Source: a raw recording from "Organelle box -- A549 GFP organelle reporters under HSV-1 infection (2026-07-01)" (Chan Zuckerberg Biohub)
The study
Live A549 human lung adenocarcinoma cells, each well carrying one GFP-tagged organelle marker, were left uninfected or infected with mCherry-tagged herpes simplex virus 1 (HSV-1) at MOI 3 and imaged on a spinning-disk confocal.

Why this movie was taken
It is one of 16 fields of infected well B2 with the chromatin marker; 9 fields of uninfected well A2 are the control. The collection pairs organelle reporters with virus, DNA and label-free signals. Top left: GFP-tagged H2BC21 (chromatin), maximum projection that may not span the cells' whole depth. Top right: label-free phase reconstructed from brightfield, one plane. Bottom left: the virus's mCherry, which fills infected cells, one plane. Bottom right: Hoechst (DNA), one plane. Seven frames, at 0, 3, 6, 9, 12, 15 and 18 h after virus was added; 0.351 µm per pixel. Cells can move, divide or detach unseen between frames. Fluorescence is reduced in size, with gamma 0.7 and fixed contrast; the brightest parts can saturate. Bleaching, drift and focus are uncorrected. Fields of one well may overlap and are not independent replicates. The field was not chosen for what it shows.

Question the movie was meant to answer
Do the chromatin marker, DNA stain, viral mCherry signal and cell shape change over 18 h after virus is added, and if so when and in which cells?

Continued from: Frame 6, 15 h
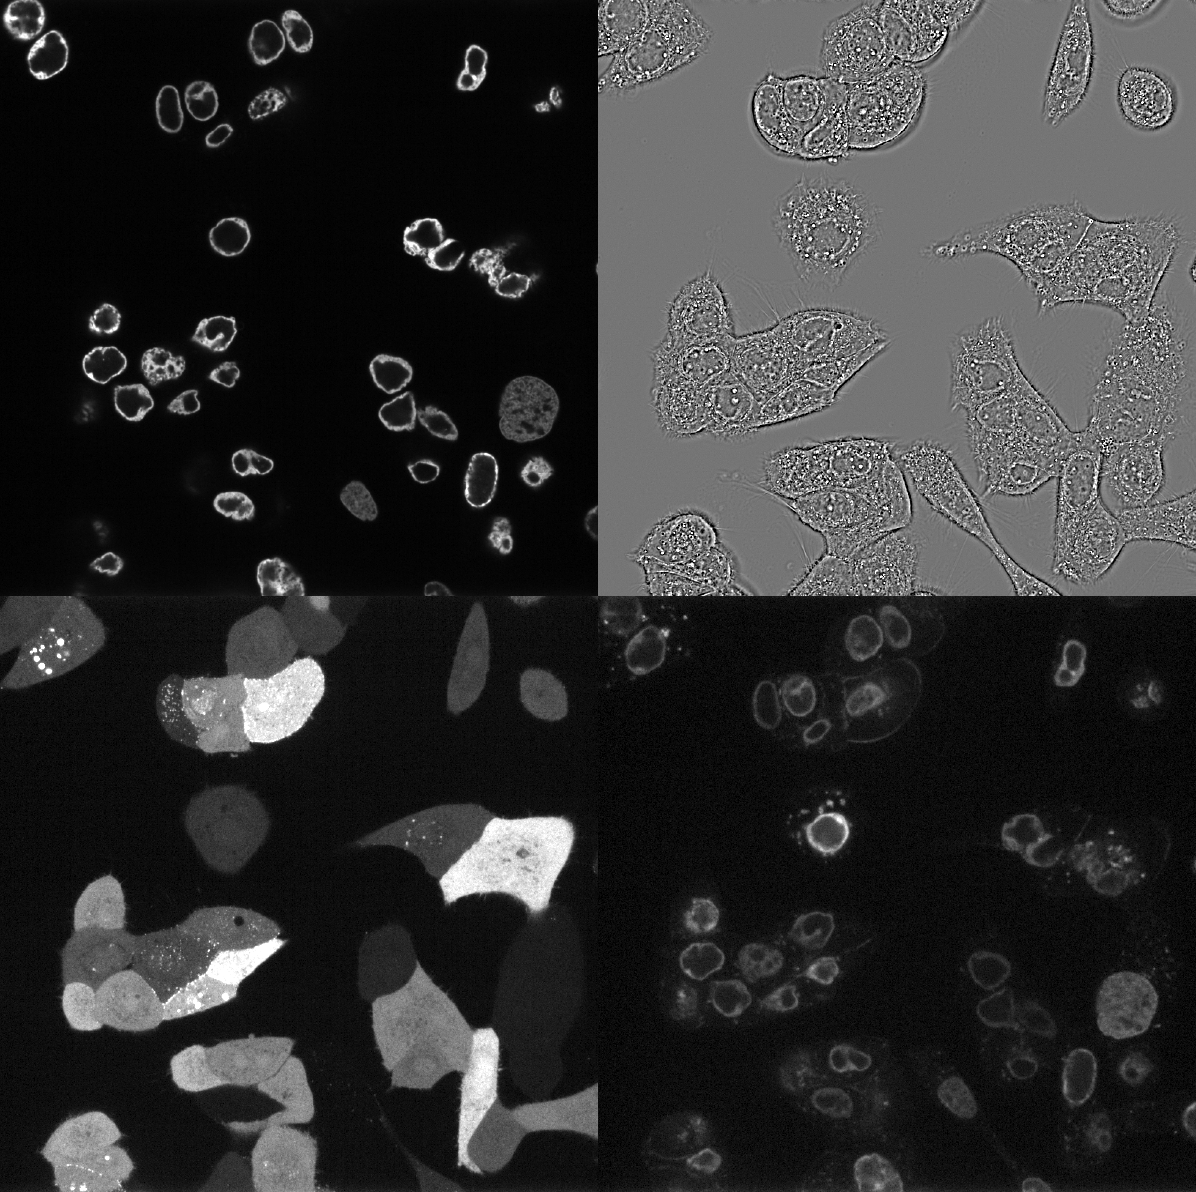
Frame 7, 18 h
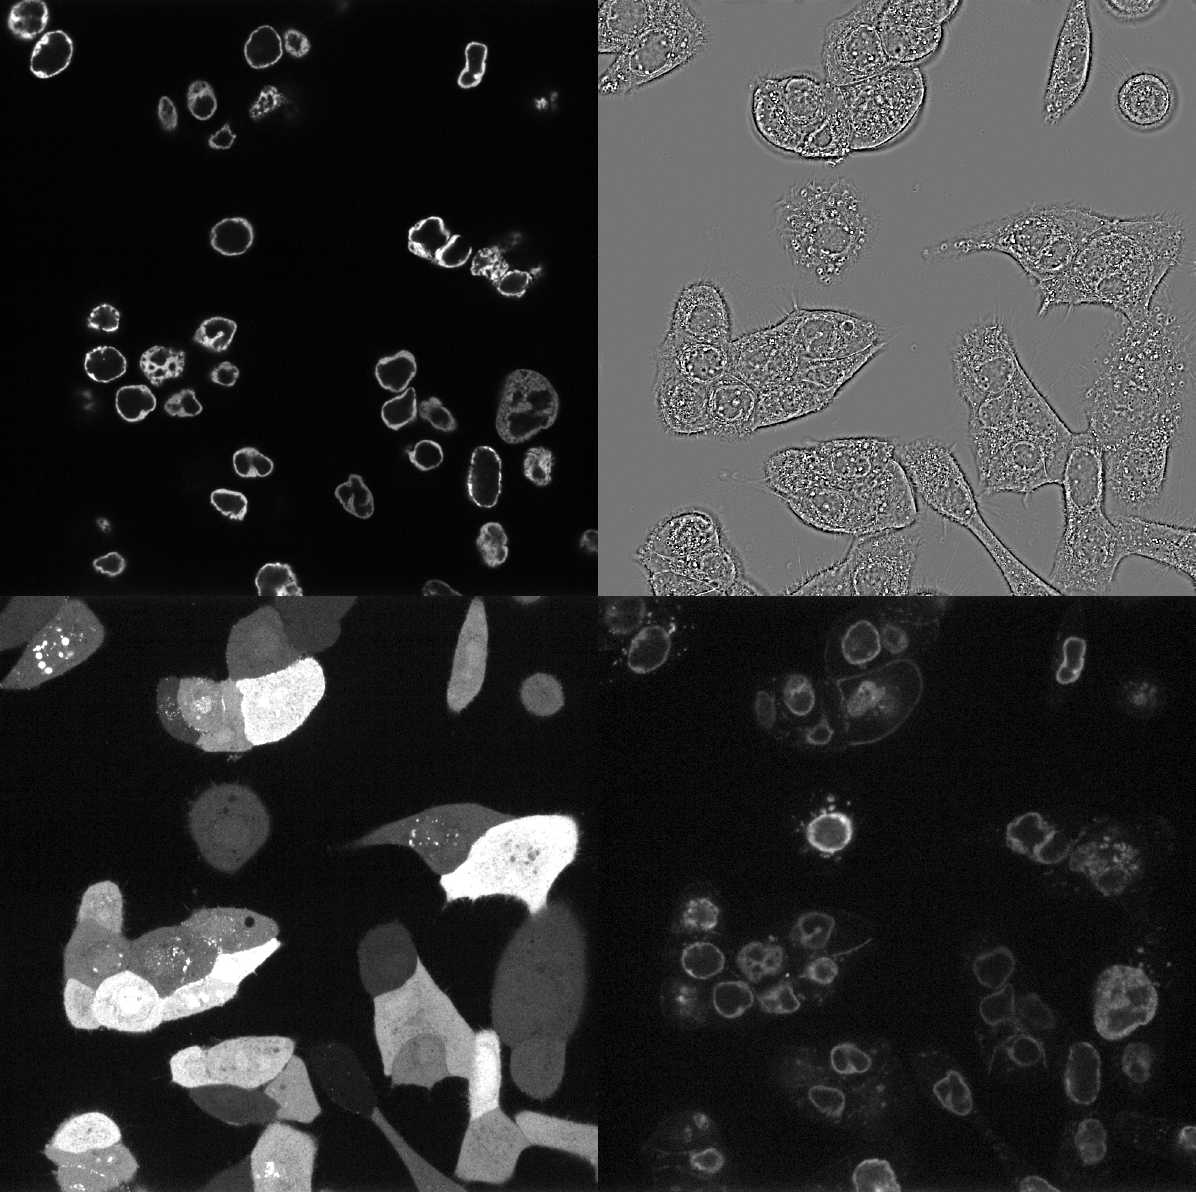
HSV-1 has now reached the last clear holdouts. The lower spindle cell was delayed: its evenly mottled nucleus has opened into H2B-poor cavities with a chromatin rim, Hoechst follows, and faint mCherry fills the cell in the same interval. The giant cell does the same on a larger scale, its gaps merging into broad cavities as mCherry rises about fourfold. Low-dose or slow initial infection could explain this lag, as could progeny virus from neighbours; the movie cannot separate them. The weakly lit cell in the lower island also rises about fourfold while its nuclear cavity widens.

Earlier-infected cells keep gaining mCherry, with one in the left island roughly doubling. Several upper-island nuclei shrink, possibly late damage or movement out of the imaged depth. The round cell's H2B fragments fade, yet its mCherry still rises, arguing against a leaky membrane.

In the central island, a sharp border still encloses the dimmer cell, so it has stayed separate. The right-hand area remains evenly bright around several nuclei, as a stable syncytium would. Most cells remain attached, so extensive nuclear remodelling here has not meant lysis by 18 h.

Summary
HSV-1 turned spread A549 cells with mottled, nucleolus-pitted nuclei into virus-expressing cells whose chromatin lined the nuclear rim. At 0 h no cell was filled with mCherry, and one mitotic cell completed division by 3 h; no later mitosis was seen. At 3 h one rounded cell already showed a faint mCherry fill and its island had contracted. By 6 h a subset had large cavities poor in both H2B and Hoechst, with mCherry bright in one area and faint in about nine. These cavities are probably viral replication compartments, which in other work displace host H2B as they grow (PMC6832731). By 9 h expression was widespread but uneven; at 12 h and 15 h most lagging cells followed, and by 18 h even the giant-nucleus cell and the lower spindle cell had changed. Unequal viral dose, different cell states or secondary spread could explain the staggering. Most cells stayed attached, and two spread again after rounding or retracting. One right-hand area stayed evenly filled around several nuclei from 6 to 18 h, so a few cells probably fused.

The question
Largely answered. H2B and Hoechst change together, from mottled (0 h) to cavities and rims in a subset (6 h), just under half (9 h) and nearly all in view (15 to 18 h). mCherry is detectable in one cell at 3 h, widespread at 9 h and rises to 18 h. Three uninfected A2 fields show no mCherry and no marginated nuclei through 18 h, continue to divide, and spread from about 68% to 92% of the field; here cover falls from about 71% to 60%. This supports attributing cavities and lost spreading to infection, and a second B2 field agrees. Individual rounding is less specific. Three-hour gaps blur onset times. Nuclear Hoechst also falls by roughly half or more in uninfected fields, so its general decline cannot be read as viral loss of DNA.

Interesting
1. Visible mCherry accompanies or precedes large cavities, rather than following them. The first lit cell (3 h), a right-edge cell (9 h) and the giant cell (12 h) had mCherry with mottled nuclei, and all hollow nuclei at 9 h had mCherry. Reporter expression may start before replication compartments grow large. The order is fairly certain in these cells, but limited by 3 h sampling and detection. Test with an ICP8 or EdU marker at shorter intervals, with and without a viral polymerase inhibitor.

2. Shape loss can reverse: the formerly tailed cell rounded at 6 h and spread again by 9 h, and the small upper-right cell retracted at 12 h and respread by 15 h, both while their nuclei hollowed. The upper island stayed domed. Adhesion may be loosened transiently. I am moderately confident in the reversal. Track focal adhesions in mock and infected cells.

3. Hoechst outlines the edge of the strongest mCherry cell in the upper island, faintly at 12 h and clearly at 15 and 18 h, but not at 6 h. This could be surface-bound virions or altered dye partitioning into membrane; bleed-through of mCherry alone would fill the cell. The outline is clear; a virion explanation is speculative. Test with surface glycoprotein staining, capsid labelling and infected cells without Hoechst.

